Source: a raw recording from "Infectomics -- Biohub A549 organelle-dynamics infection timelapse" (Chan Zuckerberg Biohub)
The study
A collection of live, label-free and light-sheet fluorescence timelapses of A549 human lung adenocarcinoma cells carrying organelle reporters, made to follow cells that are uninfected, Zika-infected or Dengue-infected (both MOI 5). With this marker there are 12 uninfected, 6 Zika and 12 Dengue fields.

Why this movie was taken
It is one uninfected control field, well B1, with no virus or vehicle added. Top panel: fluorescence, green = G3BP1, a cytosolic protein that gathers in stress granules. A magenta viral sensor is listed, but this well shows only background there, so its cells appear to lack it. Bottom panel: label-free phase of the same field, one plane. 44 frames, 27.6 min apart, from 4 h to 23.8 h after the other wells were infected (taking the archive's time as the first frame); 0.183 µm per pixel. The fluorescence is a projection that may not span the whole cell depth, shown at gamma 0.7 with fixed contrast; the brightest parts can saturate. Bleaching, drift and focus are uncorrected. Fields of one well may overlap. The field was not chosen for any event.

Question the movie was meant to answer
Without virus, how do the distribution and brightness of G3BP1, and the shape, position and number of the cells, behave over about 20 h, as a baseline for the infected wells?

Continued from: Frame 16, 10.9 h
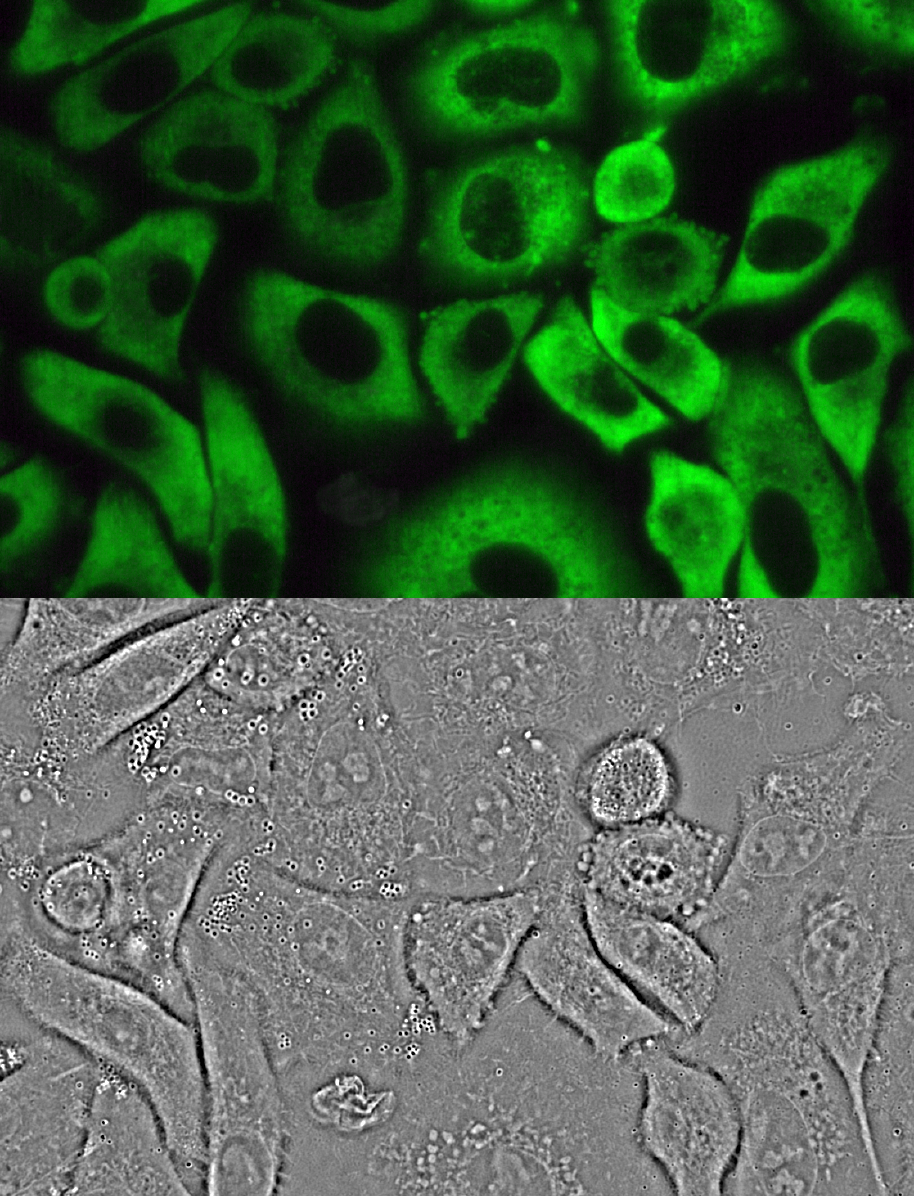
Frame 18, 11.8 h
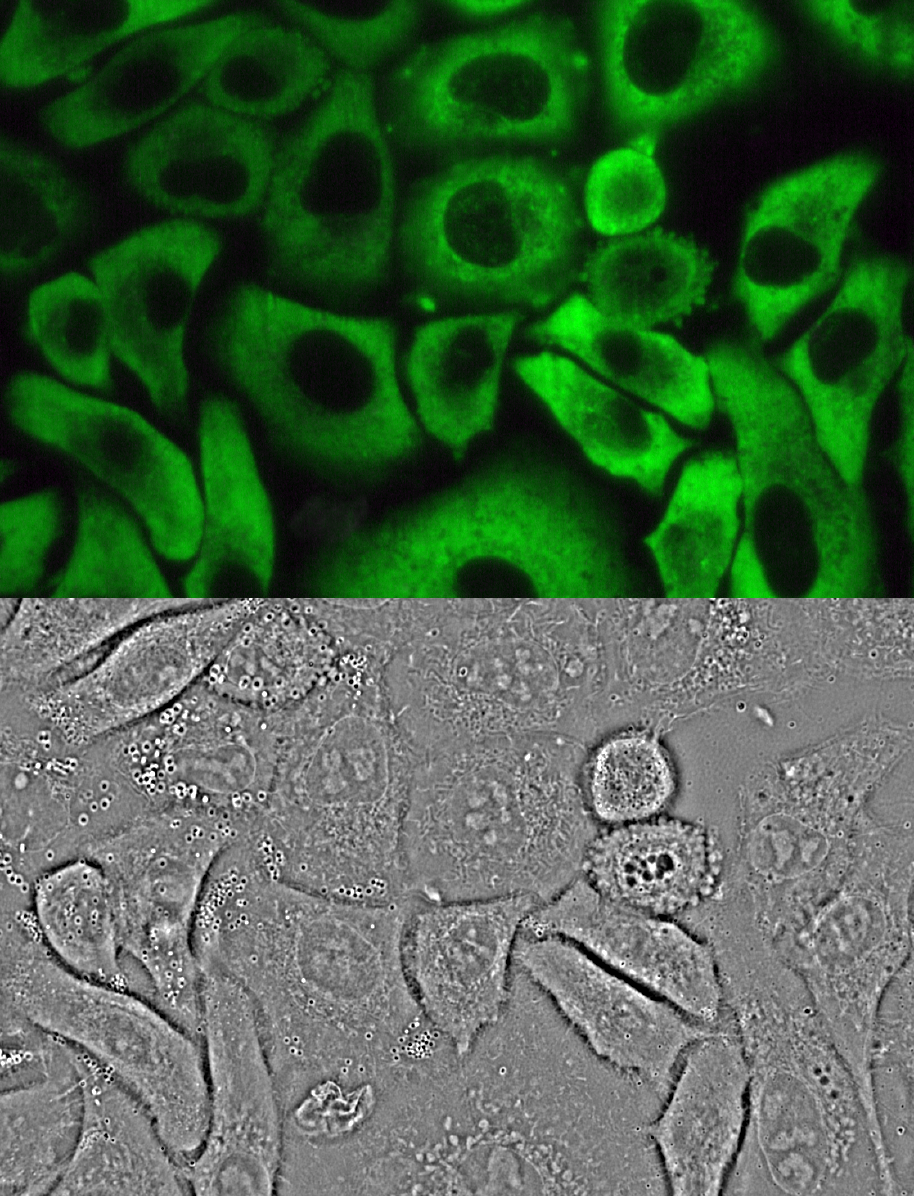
The round cell at the left is a living cell regaining adhesion. It keeps a G3BP1-poor nucleus as it enlarges by 11.4 h and flattens into an angular shape by 11.8 h. No sister appears, and only a refractile patch remains over the neighbouring cell, so a rounded cell coming down from its neighbour and re-attaching fits better than respreading after a division.

The triangular central cell also recovers: its knobbly edge persists at 11.4 h and is nearly smooth by 11.8 h, so the blebbing was transient, probably ending as its cortex re-formed. The persistent blebber does not follow. It keeps its fringe and vacuole-like bodies, at least one coinciding with a G3BP1-free spot, yet retains G3BP1, so it has not lysed. The ball above it stays round and undivided nearly two hours after rounding, making ordinary mitosis less likely.

To the blebber's right, a cell has withdrawn its long tail by 11.4 h, consistent with rear detachment during migration. The indented nucleus of the upper daughter fills out. Cytoplasmic stress granules remain absent; the bright fleck beside its sister lies at the cell margin and is probably a membrane remnant.

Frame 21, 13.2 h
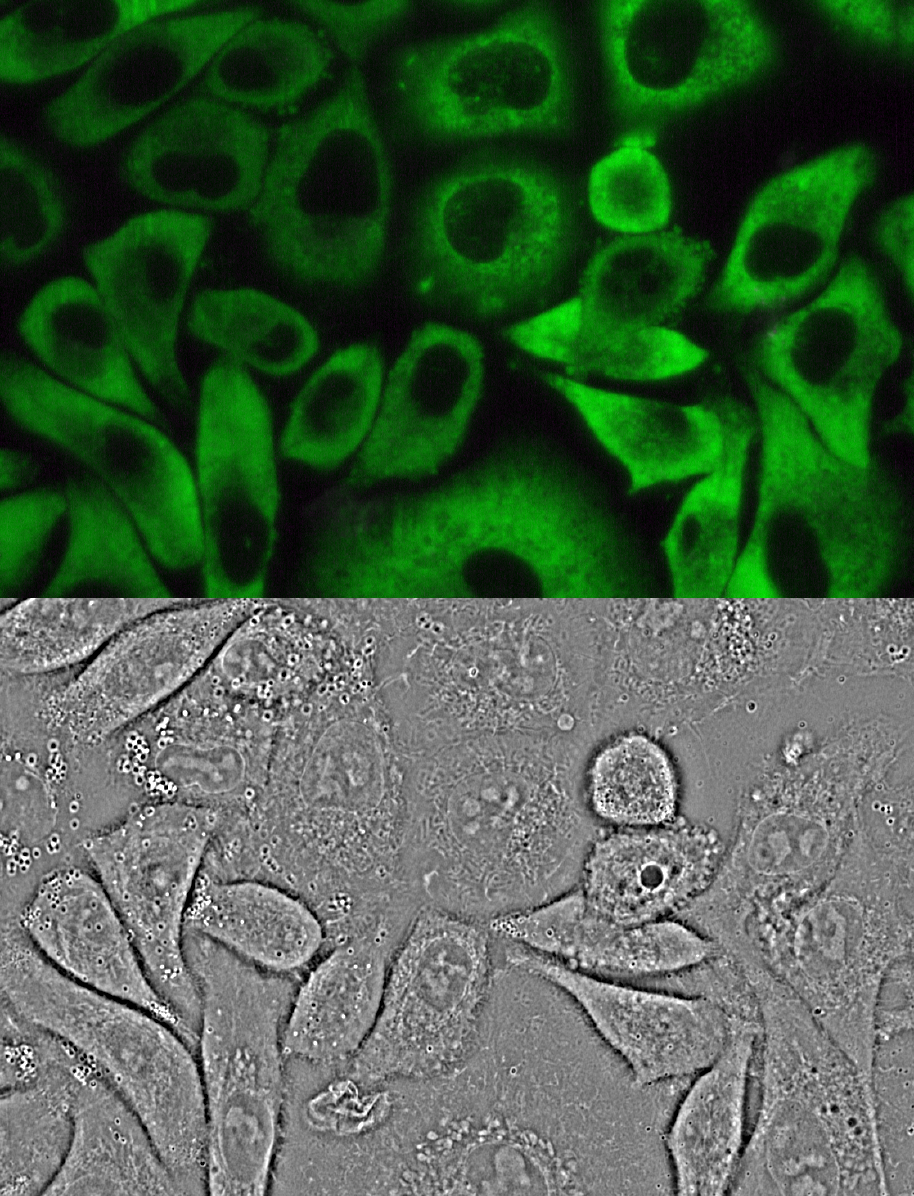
The broad cell left of the triangular cell has completed a division. Still flat with a sharp G3BP1-poor nucleus at 11.8 h, it is a ball ringed by retraction fibres at 12.3 h, and G3BP1 fills the former nuclear space, consistent with envelope breakdown. It stays round at 12.7 h, and by 13.2 h two daughters are flattening with G3BP1-poor nuclei, so rounding through division took less than about 1.4 h. The triangular neighbour has meanwhile extended into the vacated space, probably because its edge was freed to advance.

The blebber shows three large dark bodies at 12.7 h but only one, about 4.5 µm across, with small ones around it at 13.2 h. They may have fused, or the others may have left the phase plane; one plane cannot tell which. Its lower-left edge has smoothed and now overlaps the bright cell beneath, while blebs persist opposite, suggesting partial recovery of its cortex and adhesion. The ball above, over three hours rounded, keeps its central gap, further weakening mitosis. No clear stress granules form.

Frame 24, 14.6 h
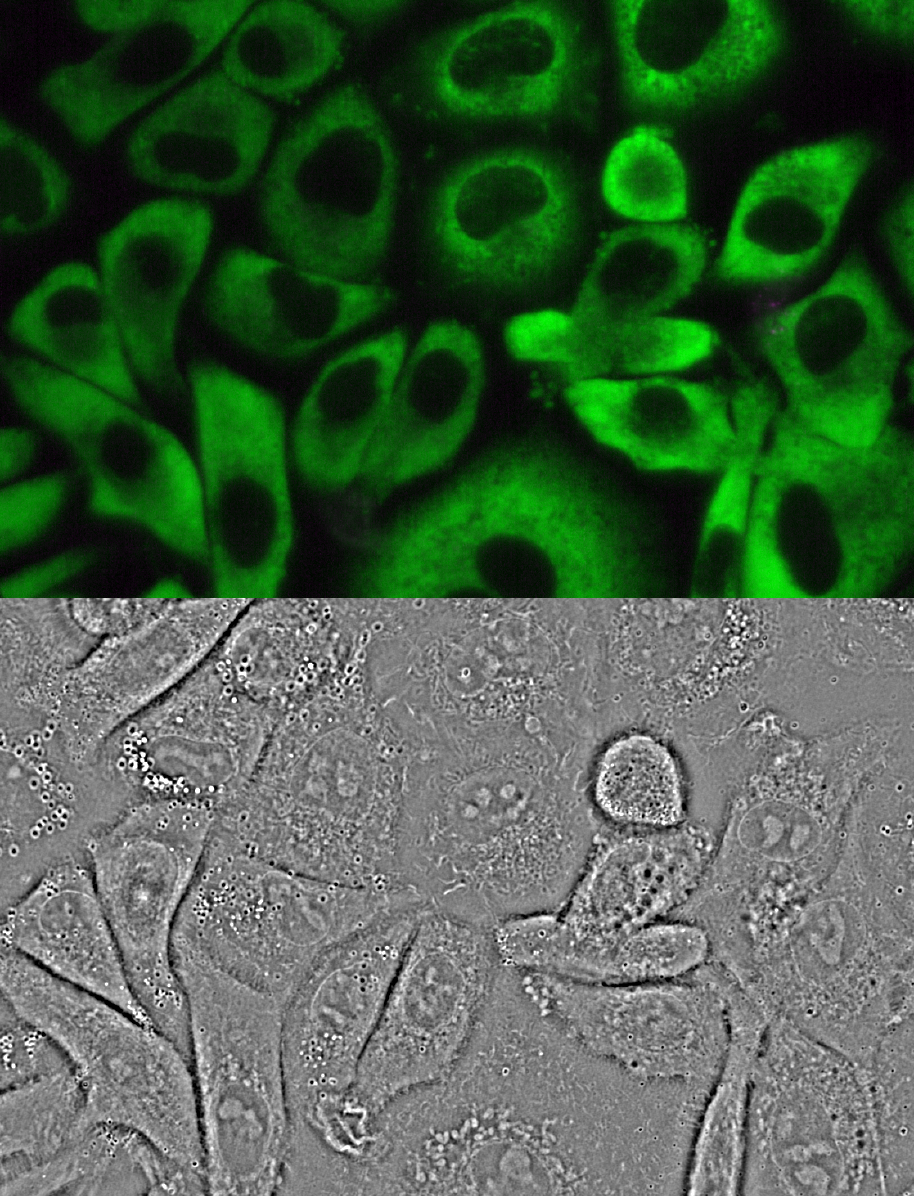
One division finishes while another begins. The compact, smooth oval daughter flattens by 13.7 h, and by 14.6 h it is stretched between its neighbours with a larger G3BP1-poor nucleus, consistent with adhesions forming and post-mitotic nuclear growth. Its sister below also enlarges its nucleus and comes to lie along the next cell. At the upper left edge, a cell with a clear, deeply lobed nuclear gap at 13.7 h loses that gap at 14.1 h and draws into a ball by 14.6 h, as expected on mitotic entry, though the edge cuts it.

The blebber is extending beneath the bright spindle cell: a cluster of dim, G3BP1-containing blebs emerges on the spindle cell's far side by 13.7 h, probably its advancing tip. The tapered cell there withdraws its long tip at the same time, then flattens until its nuclear gap is clear. The spindle cell's pointed ends turn blunt by 14.1 h, probably as tip adhesions release.

The blebber has several smaller dark bodies again from 13.7 h, so the single large vacuole was short-lived or moved out of the phase plane. Its partner stays a ball with a central gap after more than four hours, making mitosis unlikely. G3BP1 remains dispersed.

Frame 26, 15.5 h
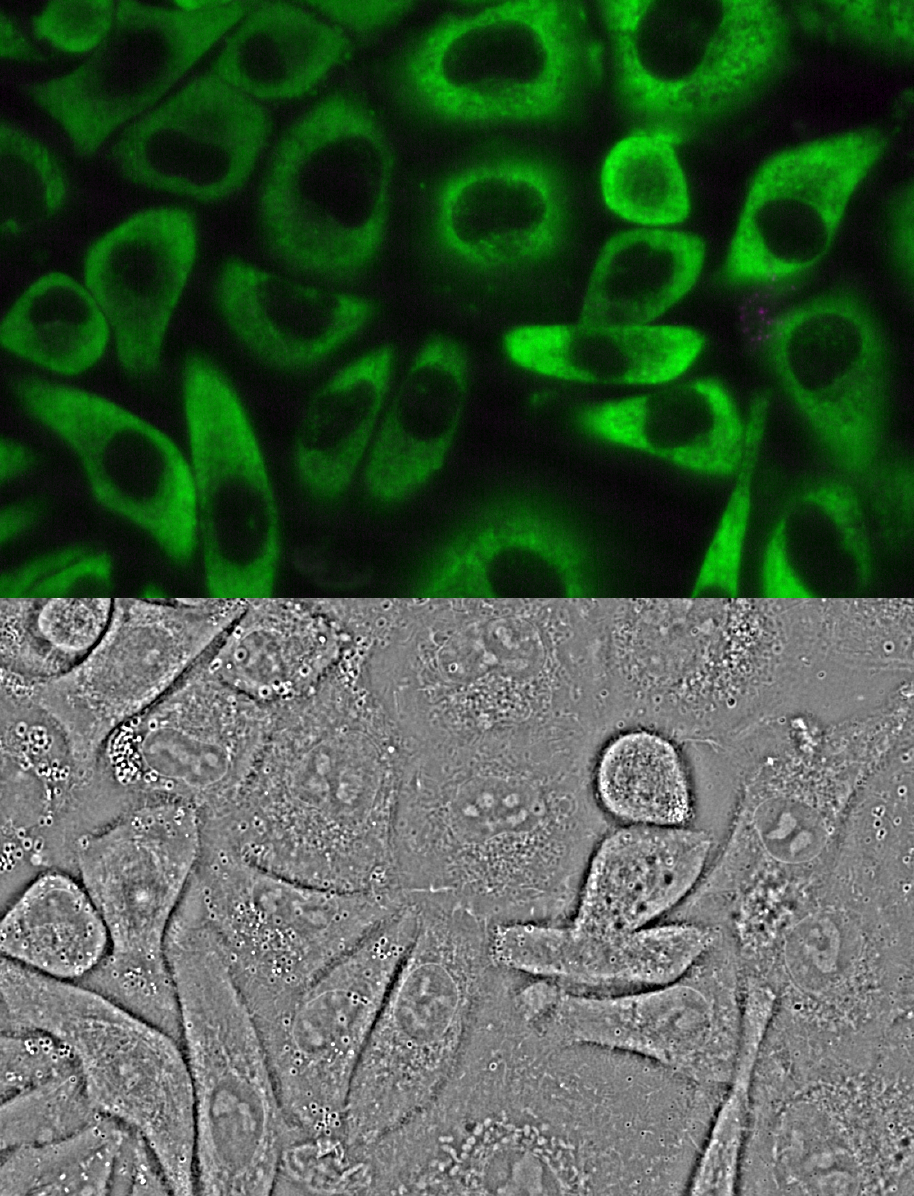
The long-term blebber has recovered: it still carries beads of membrane at 14.6 h, but by 15.1 h they are gone and its edge is smooth and angular. It has also pushed a G3BP1-containing foot beneath the bright spindle cell and out the far side, where its bleb cluster lay. The loss of blebs alongside protrusion probably means that its cortex is re-attached to the membrane and new adhesions are forming. This argues strongly against a dying cell, although its vacuole-like bodies persist.

The ball at the upper left edge has apparently divided by 15.1 h: a smaller round cell stands in its place, and the rim of a second appears just inside the field edge. By 15.5 h the first shows a faint nuclear gap.

At the left, a triangular cell rounds up by 15.5 h but keeps a G3BP1-poor nucleus, so this is either early mitotic rounding or retraction. The ball above the blebber remains undivided. At 15.5 h the imaged depth appears higher, so thin margins dim and the spindle cell's nucleus shows; flat cells need not have shrunk. No clear stress granules form.

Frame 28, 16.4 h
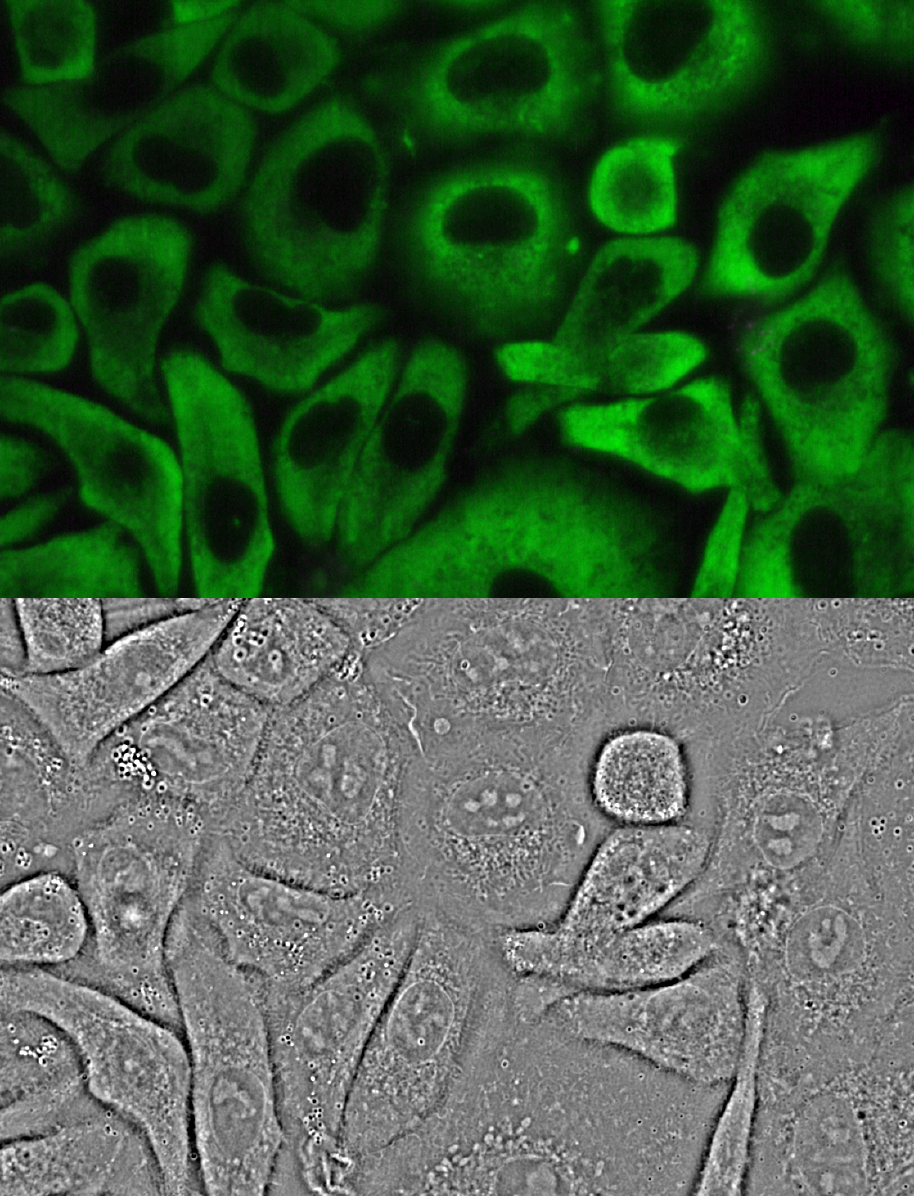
The former blebber continues to spread by crawling beneath the bright spindle cell. Its neck widens, its foot reaches farther out the other side by 16.4 h, and its dimmer cytoplasm now interrupts the spindle cell's G3BP1 signal where they cross. Continued protrusion implies that it has working adhesions and is viable, despite its vacuole-like bodies. The spindle cell is probably being partly lifted at this crossing. A lower imaged depth since 16.0 h makes the overlap easier to see and restores the thin margins of flat cells, so their apparent expansion is not growth.

At the upper left edge, the round presumed daughter of the recent division becomes angular by 16.4 h with a G3BP1-poor nucleus, consistent with post-mitotic re-attachment. The compact cell at the left keeps its G3BP1-poor nucleus without dividing, now favouring retraction over mitosis. The ball also persists undivided.

Bright G3BP1 flecks beside the large upper cells match filaments or fragments in phase, so they are probably membrane remnants rather than stress granules; the cytoplasm remains without clear granules.

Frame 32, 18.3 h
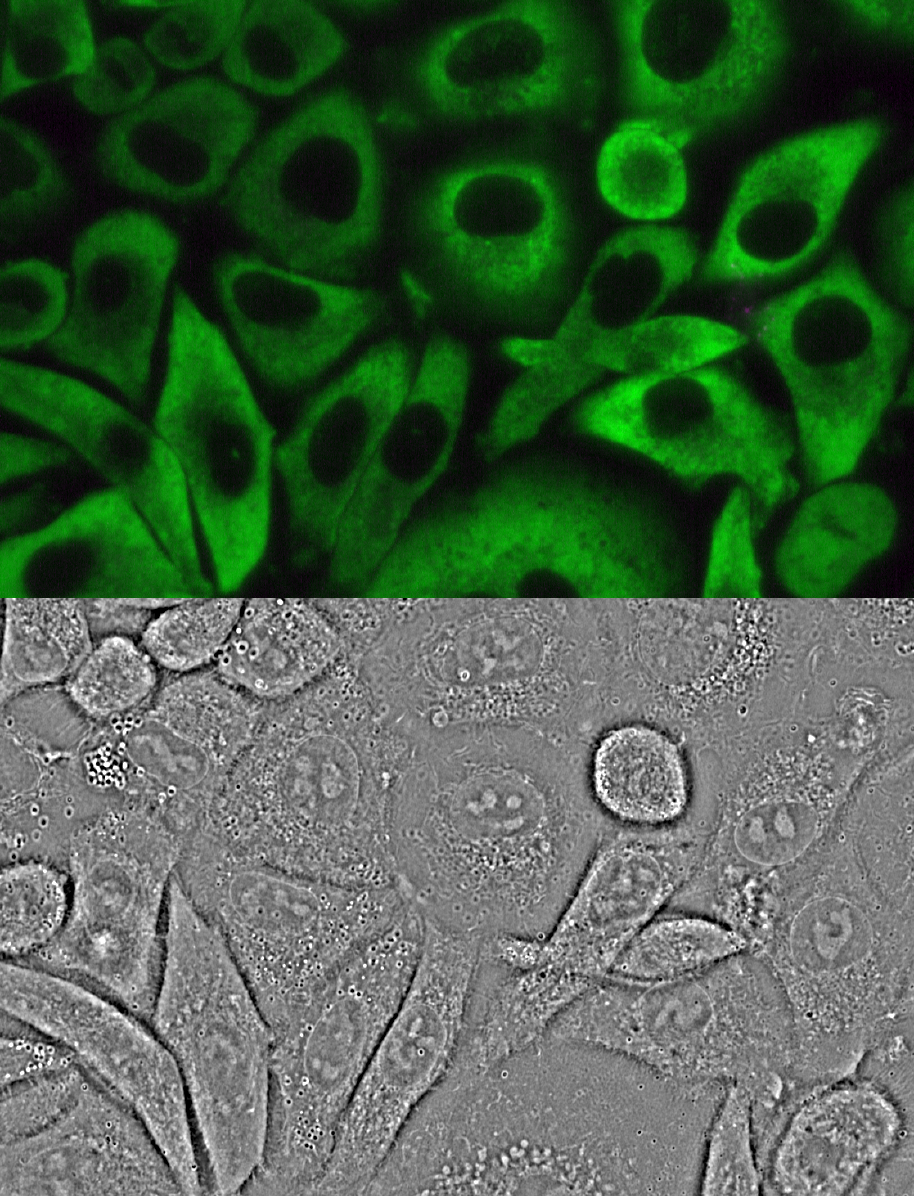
Two more divisions show how quickly these A549 cells pass through mitosis without virus. The elongated cell at the upper left draws into a broad wedge by 17.4 h and a ball filled with dim G3BP1 by 17.8 h. By 18.3 h two small cells lie apart in its place, the nearer still round with a faint nuclear gap, so cytokinesis is probably just complete. At the lower right, a flat cell keeps a sharply G3BP1-poor nucleus at 17.8 h, yet by 18.3 h it has rounded and G3BP1 pervades it except for a thin central band, probably chromosomes aligned at metaphase. Envelope breakdown and rounding therefore took under 28 min.

The former blebber extends its foot farther beneath the spindle cell. Its dark bodies largely disappear from the phase plane, and its nucleus and nucleoli become clear, further supporting recovery. The ball remains undivided with a central gap. G3BP1 forms no clear stress granules, even in the mitotic cells.

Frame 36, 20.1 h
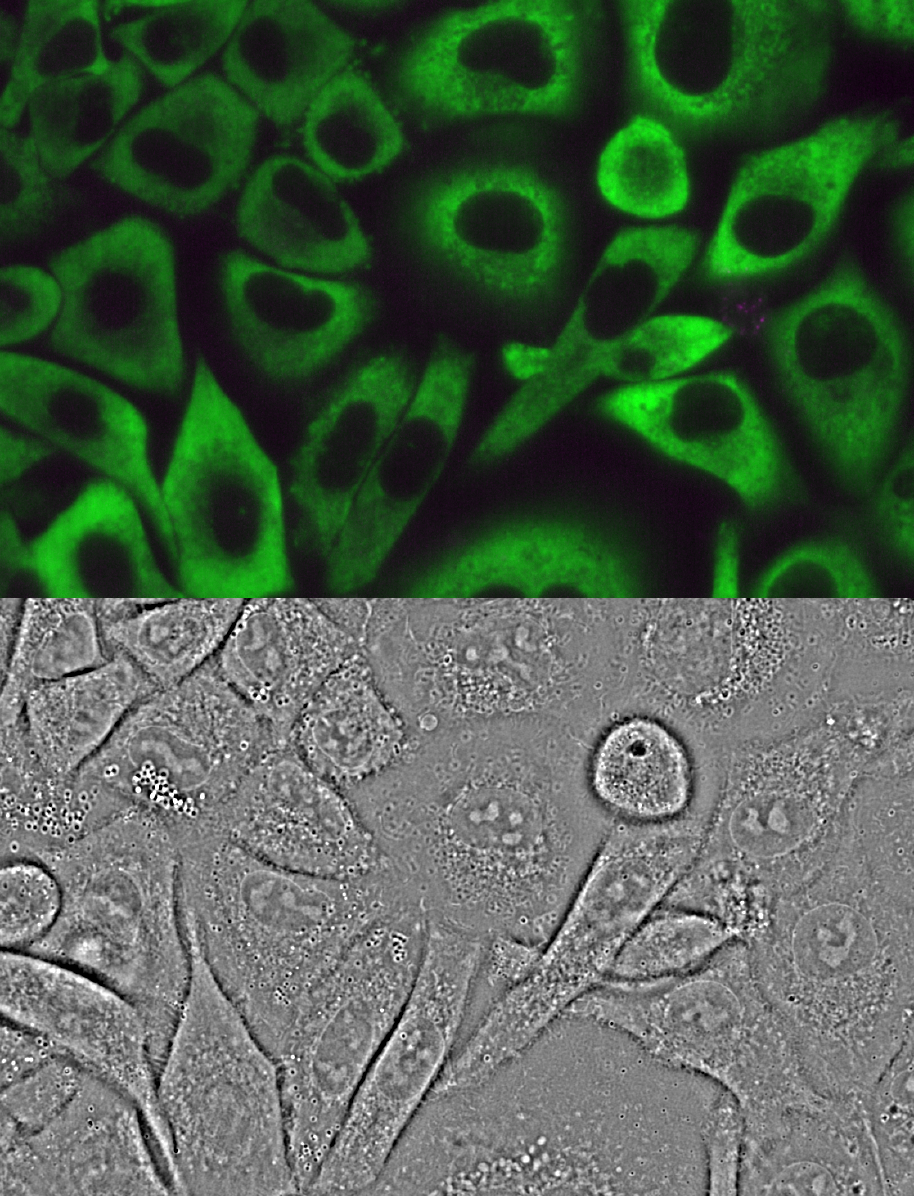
The broad cell in the upper left group completes a full division here, and both daughters recover quickly. It is still flat with a large G3BP1-poor nucleus at 18.7 h; by 19.2 h it is a ball on retraction fibres, with G3BP1 throughout except for a thin central band, probably metaphase chromosomes. By 19.7 h two daughters stand apart with small nuclear gaps and beaded margins, and by 20.1 h those gaps have enlarged, consistent with rebuilt envelopes and nuclear re-expansion. The metaphase cell at the lower right has also apparently divided by 18.7 h, with nucleated cells now flattening there, and the upper left daughters have spread.

The long-lived ball stays undivided but gains a dark, vacuole-like body by 19.7 h. It retains G3BP1, so gross lysis is unlikely, though it may be stressed. The former blebber still crosses beneath the spindle cell. Dimmer flat margins from 19.7 h probably reflect a higher imaged depth. No clear cytoplasmic stress granules form.

